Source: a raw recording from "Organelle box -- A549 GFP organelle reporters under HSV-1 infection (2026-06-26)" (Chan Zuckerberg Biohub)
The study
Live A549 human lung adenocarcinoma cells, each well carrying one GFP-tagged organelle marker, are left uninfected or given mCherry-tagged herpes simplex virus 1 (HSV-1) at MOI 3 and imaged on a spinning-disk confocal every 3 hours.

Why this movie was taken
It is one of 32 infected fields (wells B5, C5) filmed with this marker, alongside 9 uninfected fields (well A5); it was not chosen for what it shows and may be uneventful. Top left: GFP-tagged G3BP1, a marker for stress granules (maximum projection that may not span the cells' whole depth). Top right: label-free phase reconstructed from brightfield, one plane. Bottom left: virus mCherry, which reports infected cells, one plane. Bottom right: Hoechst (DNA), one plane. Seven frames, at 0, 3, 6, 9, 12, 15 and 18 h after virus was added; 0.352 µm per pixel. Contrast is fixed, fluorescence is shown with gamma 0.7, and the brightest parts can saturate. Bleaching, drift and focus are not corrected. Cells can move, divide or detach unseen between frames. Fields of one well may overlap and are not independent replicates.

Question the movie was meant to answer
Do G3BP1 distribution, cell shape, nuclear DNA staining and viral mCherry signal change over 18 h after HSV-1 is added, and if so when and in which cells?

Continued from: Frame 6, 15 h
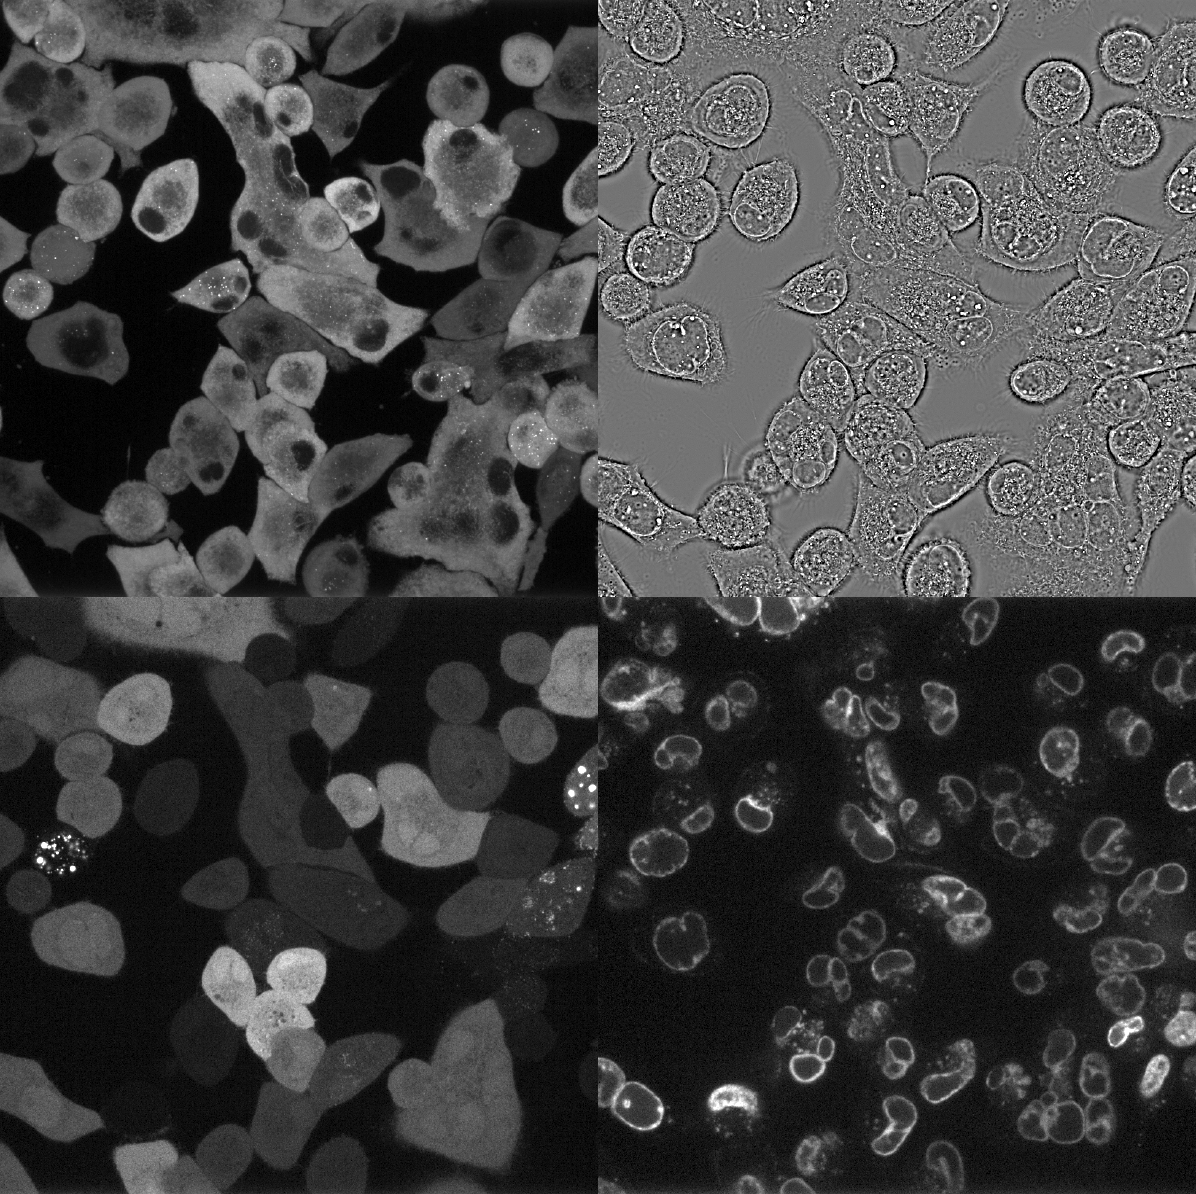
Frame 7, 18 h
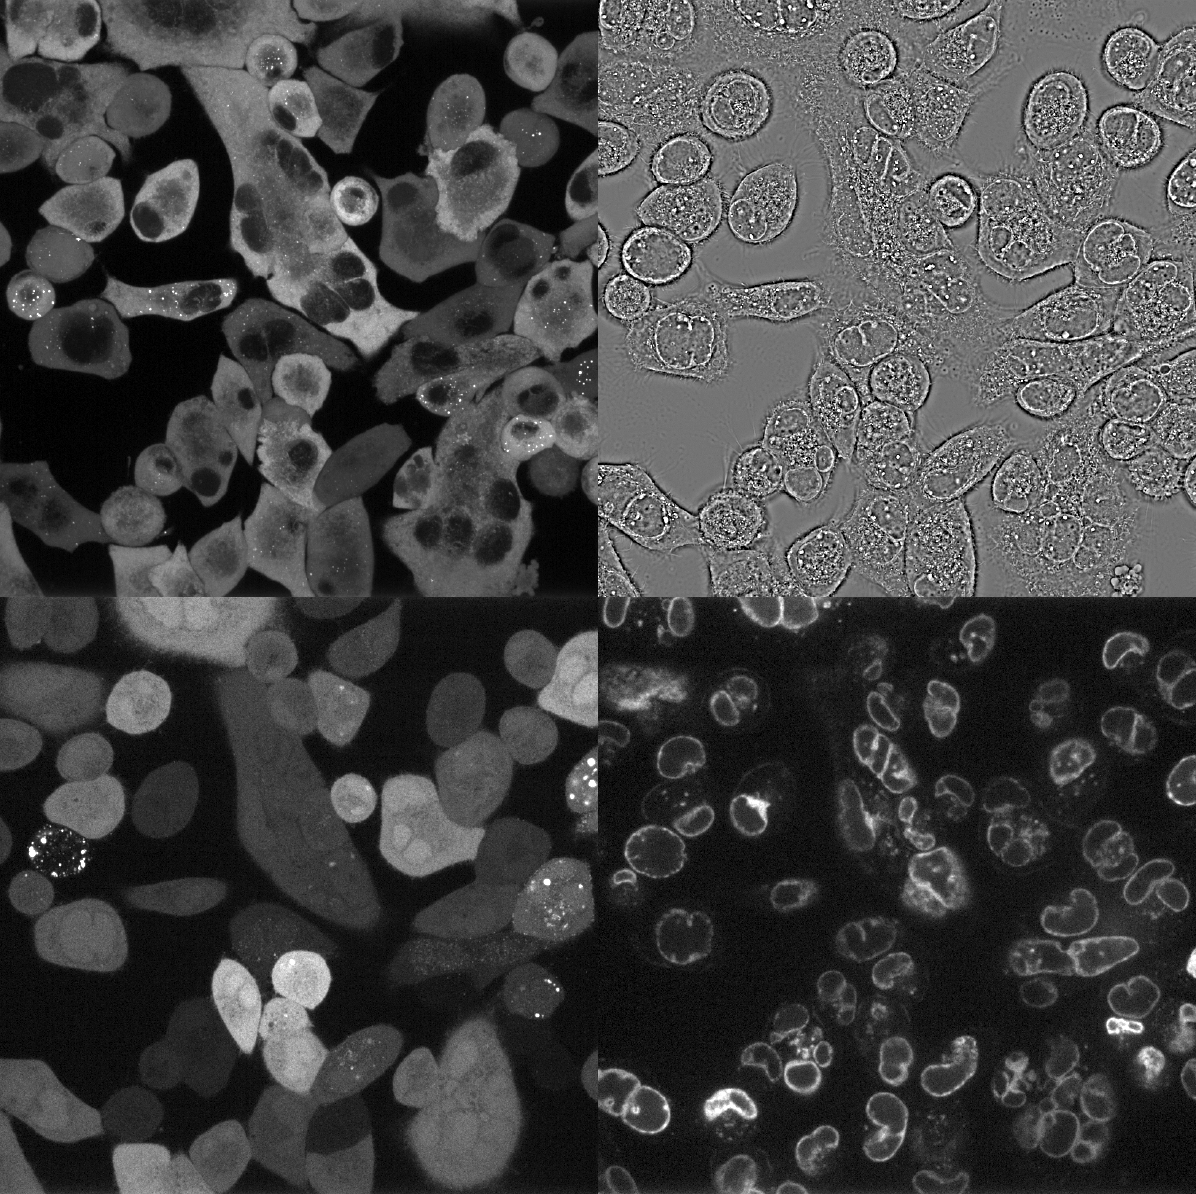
Merging extends further. At 15 h the long merged body still had a clear border with the bright-G3BP1 cell below it; by 18 h that border is gone, mCherry is nearly even along the whole length, and G3BP1 runs continuously from the brighter lower end past several nuclear groups. The body has also spread over a cell-free hole at its edge. A small dim cell lying on it has risen to the body's mCherry level but keeps a faint outline, so it may have fused, be overlapping, or have made its own reporter. This fits a growing syncytium, and shows that mCherry can rise by sharing cytoplasm as well as by new expression.

G3BP1 foci now appear in about a dozen cells, more than at 12 or 15 h, and nearly all in mCherry-positive cytoplasm. They fill the teardrop-shaped cell, now a spindle, a small round cell on the left and compact cells on the right. The right-hand cell with mCherry puncta has brightened while gaining clearer foci, which do not coincide with the puncta. Strong viral expression therefore does not exclude foci, although the brightest central cells keep G3BP1 mostly diffuse.

Overall G3BP1 signal per cell area has fallen about 40% since 0 h, against 4–12% in uninfected fields, consistent with viral shutoff of host synthesis rather than bleaching alone.

Shape change runs both ways: some cells keep spreading, while a bright mCherry cell near the centre has rounded again. Rimmed nuclei remain common.

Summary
HSV-1 takes over A549 nuclei to transcribe and replicate its DNA, while the cell can respond by stalling translation and condensing G3BP1 with mRNA into stress granules. At 0 h the sheet was nearly confluent, with mostly diffuse G3BP1 and no viral mCherry. By 3 h cells were retracting and some had rounded. At 6 h mCherry appeared in about a dozen cells, while G3BP1 foci formed in a minority, almost all without detectable mCherry. By 9 h about twenty cells clearly expressed the reporter and the sheet had broken into islands. From 12 to 18 h mCherry spread to nearly every cell at very different levels, and many rounded cells re-spread. Hoechst increasingly marked nuclear rims, consistent with replication compartments pushing chromatin outward (as in PMC6832731). Foci came in two waves: they fell sharply at 12 h, then returned at 15–18 h, now in mCherry-positive cells. The brightest cells mostly kept G3BP1 diffuse, which fits viral suppression of granules. From 12 h central cells apparently fused, and the merged body grew again by 18 h.

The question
The movie largely answers when and in which cells: all four features change. Shape changes first (3 h), with gaps and rounding, then partial re-spreading (12–18 h). mCherry appears at 6 h and is widespread by 12 h. Clustered G3BP1 foci occupy about nine to ten cells at 6–9 h, mainly with little or no mCherry, about three at 12 h, and about nine to thirteen at 15–18 h. G3BP1 signal per cell area also falls about 40%, against 4–12% in uninfected fields. Rimmed Hoechst staining rises from under a tenth of nuclei to over a quarter at 6 h, mostly before visible mCherry, and stays common. Three uninfected fields, all from one well and initially sparser, keep spreading and dividing without rounding waves, clustered foci or widespread rims, so handling alone is an unlikely cause. Which step of infection drives each change remains open: early infection can be mCherry-dark, cells are hard to follow across 3 h gaps, and single planes miss signal.

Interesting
1. Central cells merge in steps. Between 9 and 12 h three neighbours with different mCherry and G3BP1 levels become one body with even mCherry; by 18 h the cell below has joined. This suggests syncytium formation; confidence is fairly high because two labels mix, though overlap could mimic parts of it. Mixing cells with two cytoplasmic labels, imaging every few minutes and blocking glycoprotein B would test it.

2. G3BP1 foci come in two waves, mCherry-dark then mCherry-positive, and two other infected fields, one in another well, show a similar shift. The early wave may be PKR-driven stress granules or small RNase L-dependent G3BP1 bodies, which A549 cells can form (PMC7008361); the late wave may answer late viral double-stranded RNA. The shift is clear, its cause a guess. Staining for poly(A)-binding protein and double-stranded RNA, in cells lacking PKR or RNase L, would separate these.

3. One left-hand cell holds mCherry puncta from 6 h onward, and right-hand cells show them later. Because mCherry resists acid and proteolysis, the puncta could be lysosomal material, possibly engulfed debris; viral assemblies or autofluorescence are alternatives. The puncta are clear, their identity is a guess. Lysosome and capsid labelling, with an unlabelled-virus control, would distinguish them.

